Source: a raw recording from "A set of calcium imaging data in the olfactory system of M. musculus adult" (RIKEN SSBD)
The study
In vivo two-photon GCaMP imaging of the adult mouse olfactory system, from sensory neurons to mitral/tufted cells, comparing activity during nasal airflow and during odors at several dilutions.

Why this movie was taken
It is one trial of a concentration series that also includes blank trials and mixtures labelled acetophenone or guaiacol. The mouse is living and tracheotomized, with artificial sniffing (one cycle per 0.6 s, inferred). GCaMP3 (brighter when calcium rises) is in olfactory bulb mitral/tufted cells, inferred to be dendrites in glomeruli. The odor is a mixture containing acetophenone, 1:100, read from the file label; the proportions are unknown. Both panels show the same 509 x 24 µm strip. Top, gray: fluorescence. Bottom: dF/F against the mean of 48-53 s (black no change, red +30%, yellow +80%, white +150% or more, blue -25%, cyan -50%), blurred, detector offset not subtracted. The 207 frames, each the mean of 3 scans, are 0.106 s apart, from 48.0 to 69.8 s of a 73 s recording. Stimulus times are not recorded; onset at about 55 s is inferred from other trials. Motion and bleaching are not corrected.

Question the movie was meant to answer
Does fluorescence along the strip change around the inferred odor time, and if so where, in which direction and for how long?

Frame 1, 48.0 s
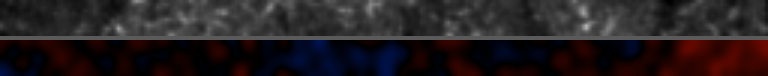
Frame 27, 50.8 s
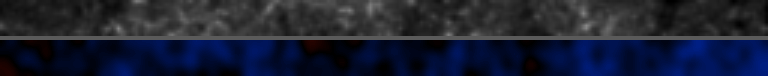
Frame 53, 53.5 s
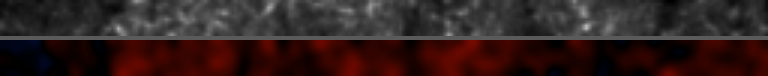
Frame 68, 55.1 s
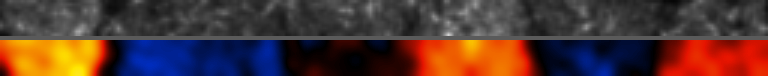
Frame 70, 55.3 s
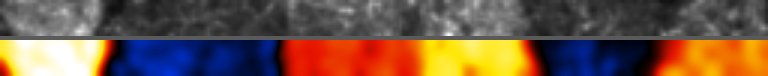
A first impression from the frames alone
Glomeruli that pulsed most with airflow are the ones later suppressed; the two weakly pulsing ones respond most to odor and hardly go below baseline. Seen: before odor, the first end and the partner swung least with the sniff (about 4-5% or irregular). They then gave the largest odor peaks (above 150% and about 110%) and afterwards reached only about -7% and about baseline. The four stretches with clearer airflow swings had smaller peaks (about 49-97%) and all reached about -20 to -28%. Inference: the suppression may mostly remove ongoing airflow-driven calcium, so its depth depends on how much of that drive a glomerulus had, not on how strongly the odor excited it. An inverse relation between airflow and odor sensitivity is a second possibility. Offset compression in the dim first end cannot explain the bright partner. Only six stretches are seen, so this is a pattern to test.

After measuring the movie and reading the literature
Suppression depth tracks how strongly airflow drove each glomerulus
In four odor trials of one mouse, spots in the olfactory bulb that pulsed more with each puff of air tended to dim more after the odor, and in 17 of 19 clear cases their pulsing nearly stopped, as if the odor had silenced ongoing airflow-driven activity.

No movie stops the airflow without odor, so the cause proposed here is untested; and one test ran partly against it.

Mitral and tufted cells, the output neurons of the olfactory bulb, are partly driven by air alone. Six stretches of this strip, probably six glomeruli, pulse at the artificial sniff rate before odor. The first reader noticed that those pulsing least were later suppressed least and thought they also answered odor most.

The first half holds. Pulse amplitude and later drop rank alike in four of four odor trials (rho 1.0, 1.0, 1.0, 0.83; fixed window 0.94, 0.89, 0.94, 0.60). The blank shows little drop in five of six stretches. The second half does not hold: odor peak and pulse are unrelated in four of four trials. Detector offset also made the dim first end look almost unsuppressed; it falls by about a quarter.

What suppression removes is visible. In 17 of 19 suppressed stretch-trials, pulsing falls below 30% of its former size. The patch and opposite end go nearly flat while the partner, in the same frames, pulses more strongly. Airflow had therefore not stopped, and tissue movement is unlikely. In those 17 the drop is 2.90 times the former half-amplitude, SD 0.33. During recovery mean and pulse return together in 13 of 17 cases (r > 0.9). The first end was brighter and pulsed about three times more in the guaiacol trials, yet in its three silenced trials it sank to a similar floor: 0.39, 0.35, 0.32 from 0.51, 0.81, 0.91. That is what losing a sniff-driven component predicts, if the black level is shared by all movies.

Against it: inert background light would shrink pulse and drop together, and within single glomeruli small columns show the same relation in four of five. Dilution therefore contributes, and may account for part of the ranking, though not for the end of pulsing. The ratio is not universal; glomeruli differ consistently. Across trials the relation has the wrong sign in the centre and partner. The partner is never suppressed because it stays excited, not simply because it has little to lose. Even in the blank the first end dips by 0.18.

Whether the drive is lost in the nose or by inhibition in the bulb is untested. The claim covers six stretches in four odor trials of one mouse.

The principle is known: PMC6597857 reports that suppression in these cells is seen only when ongoing activity is high. What may be new is the graded relation across glomeruli and the shared floor in one of them. The source paper was not available.

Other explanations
1. Shared denominator: inert background light (neuropil, unremoved offset) shrinks pulse and drop together. FOR: inside single glomeruli, 12-px columns show the same amplitude-drop relation, rho 0.93 in P, 0.71 in E2, 0.68 in B, 0.38 in C, -0.43 in E1 (4 of 5 positive, main movie), where dilution differences are the simplest cause. AGAINST: absolute amplitude and absolute drop correlate, rho 0.90 in 17 silenced cases, though expression could link them; odor peaks do not follow; pulsing truly stops; E1's floor test. About 25% as the main cause of the ranking across glomeruli, and a contribution is likely. It does not explain why pulsing stops.
2. Inverse relation of airflow and odor sensitivity. Against: rho -0.49, 0.14, -0.37, -0.31, none significant. About 5%.
3. E1's weak pulsing is a temporary state, perhaps an aftereffect of earlier acetophenone. For: pulse on a common scale 0.055, 0.063 (acetophenone), 0.073 (blank), 0.152, 0.183 (guaiacol). Assumes one black level and file order = trial order. About 65% for E1; compatible with the main explanation.
4. Motion, focus, bleaching. Against: drift at most 0.3 px, neighbours move in opposite directions, D pulses when P and E2 stop, blank lacks large drops. About 3%.
5. Loss of sensory-neuron drive versus inhibition in the bulb: both would remove airflow drive; these movies cannot separate them.

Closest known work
NEAREST: PMC6597857 (opened by passages): artificial inhalation and two-photon GCaMP6f in mitral/tufted cells; detecting suppression 'was clearly dependent on baseline activity levels', and a decrease is apparent only when ongoing activity is high enough. Same principle, in single cells at 0.25 Hz. Left as new here: a graded relation between pre-odor pulse amplitude and depth across six glomerular stretches in one mouse, loss of pulsing at the floor (17 of 19), and one stretch whose floor stays similar while its resting level nearly doubles.
PMC5179112 (opened by passages): respiration-coupled mitral firing reduced or abolished by lateral inputs, mostly in its model; no glomerular calcium relation in the passages read.
PMC13116878 (opened by passages): basal glomerular activity differs between glomeruli and falls when a nostril is plugged; no link to odor-suppression depth in the passages read.
PMC11908152 (opened by passages): suppressed and non-monotonic mitral/tufted glomeruli, including acetophenone; not related to sniff pulsing in the passages read.
PMC7378796 (opened by passages): baseline sniff-locking differs between mitral and tufted cells.
PMC3610170 (opened by passages): clean-air sniffing modulates mitral/tufted fluorescence.
PMC3166066 (not opened, abstract): tests a sensory-neuron origin of spontaneous mitral/tufted activity.

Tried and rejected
Inverse airflow/odor sensitivity: 0 of 4 trials significant. Offset as cause of the ranking: it stands with and without offset, though offset exaggerates E1's shallowness. Choice of deepest window: a fixed 63-67 s window keeps rho 0.94, 0.89, 0.94 but only 0.60 in Gua8100. Motion: pulsing stops in some stretches while D keeps it. D as a simple low floor: D pulses more than before in 3 of 4 trials; its onset dips (-0.16 in both acetophenone trials, not beyond baseline in guaiacol) are too brief to prove a floor. One universal ratio: rejected, glomeruli differ. Shared background: not rejected; within-glomerulus columns support a contribution. A check failed on syntax and was rerun as 27.

Could processing have made it? The strip is an excerpt in space (24 um high, one plane) and time (48.0-69.8 of 73 s), so later recovery is unseen and E1, E2 are cut off by the edges. Averaging three scans lowers 1.67 Hz amplitude by about 5% equally everywhere (calculation), so it cannot rank glomeruli. The colour panel's top (+150%) caps E1's raw peak. The black level and unknown neuropil share can create part of the relation.

